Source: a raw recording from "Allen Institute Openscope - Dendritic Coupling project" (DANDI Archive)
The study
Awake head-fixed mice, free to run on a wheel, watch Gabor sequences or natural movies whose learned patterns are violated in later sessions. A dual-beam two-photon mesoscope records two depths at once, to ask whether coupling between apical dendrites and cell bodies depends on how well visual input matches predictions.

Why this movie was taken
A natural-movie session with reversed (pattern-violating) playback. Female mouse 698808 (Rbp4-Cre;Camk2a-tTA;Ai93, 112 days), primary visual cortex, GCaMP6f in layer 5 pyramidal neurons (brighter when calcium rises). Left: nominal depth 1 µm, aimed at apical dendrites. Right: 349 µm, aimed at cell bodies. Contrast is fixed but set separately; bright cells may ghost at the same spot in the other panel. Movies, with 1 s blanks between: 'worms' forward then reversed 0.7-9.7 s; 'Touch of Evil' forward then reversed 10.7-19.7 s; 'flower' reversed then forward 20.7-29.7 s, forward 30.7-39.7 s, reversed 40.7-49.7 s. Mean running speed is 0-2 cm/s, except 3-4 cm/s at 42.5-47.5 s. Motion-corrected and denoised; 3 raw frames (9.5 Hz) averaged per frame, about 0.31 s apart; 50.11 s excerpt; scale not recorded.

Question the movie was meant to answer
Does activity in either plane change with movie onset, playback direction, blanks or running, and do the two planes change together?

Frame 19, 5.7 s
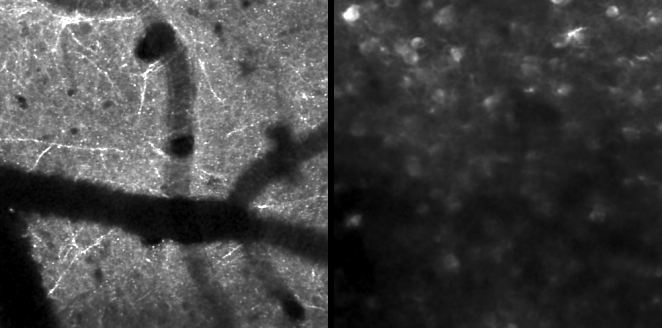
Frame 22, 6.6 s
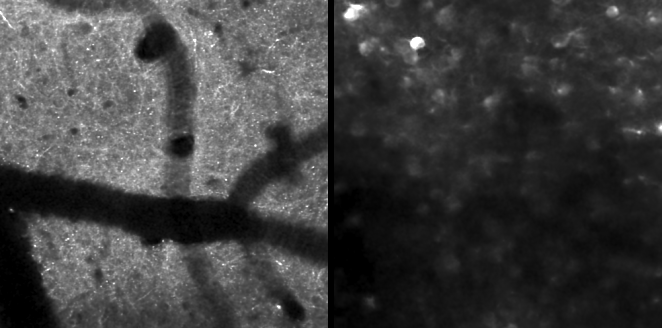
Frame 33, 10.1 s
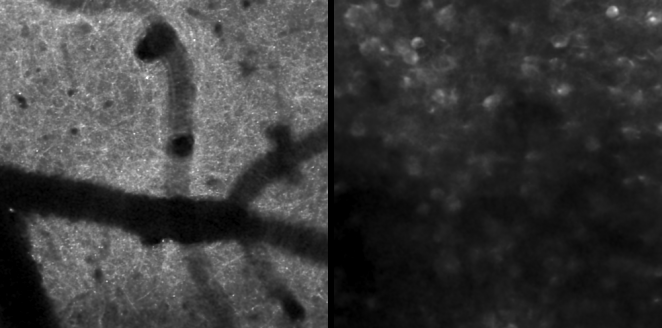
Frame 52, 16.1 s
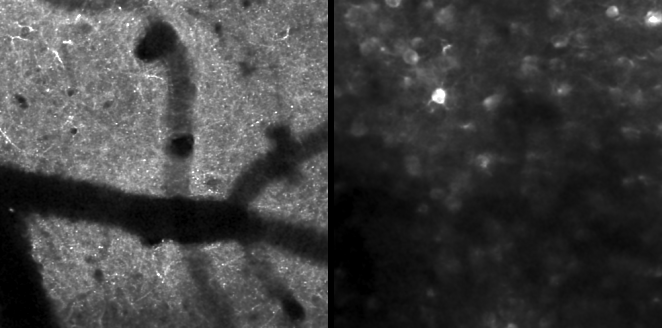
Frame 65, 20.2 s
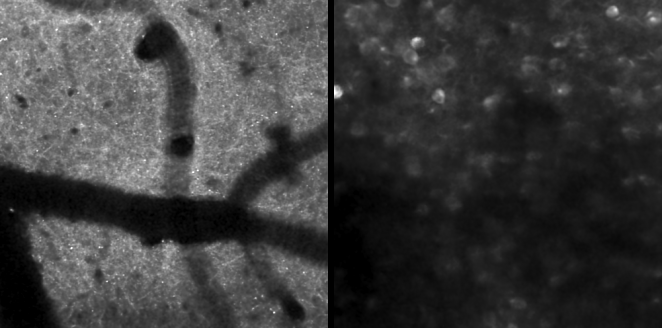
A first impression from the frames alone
The widest tuft events reuse the same branches across different movies while different somata flare. The three widest events (5.7, 28.7 and 35.6-35.9 s) fall in 'worms' and in 'flower'. The oblique branch region below the trunk is lit in all three, and the long process above the trunk appears to be lit at 5.7 and 28.7 s. The flaring somata differ each time: a field-corner soma and the cell with radiating processes, then two other somata, then a different cluster soma. A reused set of tufts across unrelated scenes suggests a recurring internally recruited ensemble, or a few highly excitable cells, rather than scene tuning. Those branches probably belong to cells not visible in the deep plane.

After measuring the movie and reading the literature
Single dendrite trees recur, not a whole group
In one mouse's visual cortex a named dendrite branch lit in all three of the largest activity bursts (weakly in one) and another in two of three, but these branches also light at different times, and a further set of twelve scattered pieces lit together as a unit in different movies and on the previous day, as single cells' dendrite trees would.

Layer 5 pyramidal cells send tufts into layer 1, where one cell's branches usually light together. Do the three widest layer 1 events reuse one set of tufts, as a recruited ensemble would?

What cannot be tested comes first. Without morphology, pupil or the full session, neither cell identity nor cause can be settled. One test also went against my reading: the tiles shared by all three events exceed an activity-preserving shuffle, 15 against 8.3, p 0.009.

The observation is partly right. The oblique branch lights in 3 of 3 events, weakly at 35.6 s, when other branches supply most of the light; the long process lights in 2 of 3. Straightened profiles show the same branches, not neighbours, and drift is negligible. Pairwise overlap beats chance in 1 of 3 pairs. Removing the two named branches takes the first pair from z 7.2 to 2.1, though 28.7 and 35.8 s keep z 4.4.

The two branches are not locked together. The oblique fires without the whole long process at 35.6 s and, eight days later, with little else visible; that later movie is noisier, so faint partners could be missed. Their order also reverses between shared events, suggestive only, given 0.31 s averaging and denoising. Their joint firing in two widest events has p 0.02 if chance is uniform and 0.18 if weighted by event size.

A clearer recurrence emerged. Twelve scattered segments light together in 'Touch of Evil', twice in 'flower', and once during Gabor patches the day before, but not in the later movie. Only one of those events is among the widest. A deep cell near (238,239) follows them (r 0.89), a candidate parent. This is what one tuft cutting through a thin plane would look like, although several cells always firing together would look the same.

The brightest somata differ between all three events, but a dim cell near (265,214) is active in two, so hidden parents outside the plane are not established; crosstalk there is not excluded.

Other movies give no above-chance triple overlap in 0 of 5, but 3 of those 5 had too few expected overlaps to be informative. Scene tuning and arousal remain open.

The nearest known result is tuft-wide, single-cell calcium events in V1 layer 5 (PMC6974354); tufts tracked over days are also published (PMC11677229). Processing could not copy a branch across 23 s or between days. The likely account is ordinary: tufts recur as units, and wide events are overlapping mixtures of them. A small preferential core is possible, not shown.

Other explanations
1. Recurring internally recruited ensemble, about 0.12. For: triple overlap p 0.009; 28.7/35.8 s residual z 4.4; the two branches' co-firing. Against: removing two branches takes 5.7/28.7 s from z 7.2 to 2.1; the branches dissociate in 2 of 4 oblique events; pairs near chance in 2 of 3.

2. Shared state (arousal, brief movement) lifting all tufts, the excitable ones most often, about 0.18. For: lit areas of the two planes covary (r 0.52). Mean running was 0-1 cm/s at the three events; pupil was not available. Untested, and can coexist with the best explanation.

3. Scene tuning: cannot tell. Captions put the events about 5 s into 'worms', 8 s into 'flower' reversed-then-forward, 5 s into 'flower' forward; no scene frame repeats enough. The twelve-segment unit firing in two films and Gabors argues against exclusive tuning for that unit only.

4. Neighbouring branches or motion: rejected for the two named branches at 5.7/28.7 s (offset 0-1 px); correct for most light in the oblique patch at 35.9 s.

5. Parents outside the deep plane: not shown. Dim soma (265,214) tracks the long process (r 0.76; 0.67 with the oblique), but superficial signal at the same spot correlates with it (r 0.63), so crosstalk or a process is not excluded.

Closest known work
Nearest: PMC6974354 (opened by passages). Awake mouse V1 layer 5; transients spread across one neuron's tuft, sibling branches r = 0.92. Same: area, layer, scattered branches firing as a unit. Differs: sparse labelling with reconstructed single neurons; the passages read do not treat many-tuft events.
PMC11677229 (opened by passages): layer 5 tufts in barrel cortex tracked across sessions; so the same tuft firing on another day is known. Differs: tactile learning.
PMC8376248 (opened by passages): layer 2/3 somatic ensembles in V1 recurring up to 46 days with core cells. Differs: somata, layer 2/3, many repeats.
PMC10860604 (opened by passages): V1 dendrites and somata over days, pattern violations.
PMC7001879 and PMC13277889: not opened, abstracts only.
Left as new: only this example, that wide layer 1 events here are overlapping mixtures of separately recurring units.

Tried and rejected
Drift and registration: shift 0.05 px or less. Hand-drawn branch masks with displaced controls were uninformative because copies cut the same bright branch; replaced by ridge-traced paths. Template match for the long process in other movies was below its mirrored null (0.20-0.21 vs 0.25-0.27), while finding it in the main movie at 0.64. Independent-pixel overlap (894 vs 376 px) ignores unequal activity. Deep overlap of 238 vs 23 px for 28.7/35.8 s partly reflects adjacent somata. High similarity at 16.1/17.3 s (r 0.60) is 1.2 s apart and may be one continuing event, so it is not used as evidence of reuse.

PROCESSING. Averaging three raw frames (0.31 s) and the authors' denoising could blur order within an event, so order differences are only suggestive; they cannot copy a branch across 23 s or between days. Max-type overlap depends on contrast clipping (412-744 saturated pixels in the largest frames). Projection through a thin plane hides the links between segments. The 50 s excerpt gives only three widest events. rec_15985833 is noisier, undenoised data (noise sd 6.8 vs 3.5), so faint companions of the solo event could be missed.

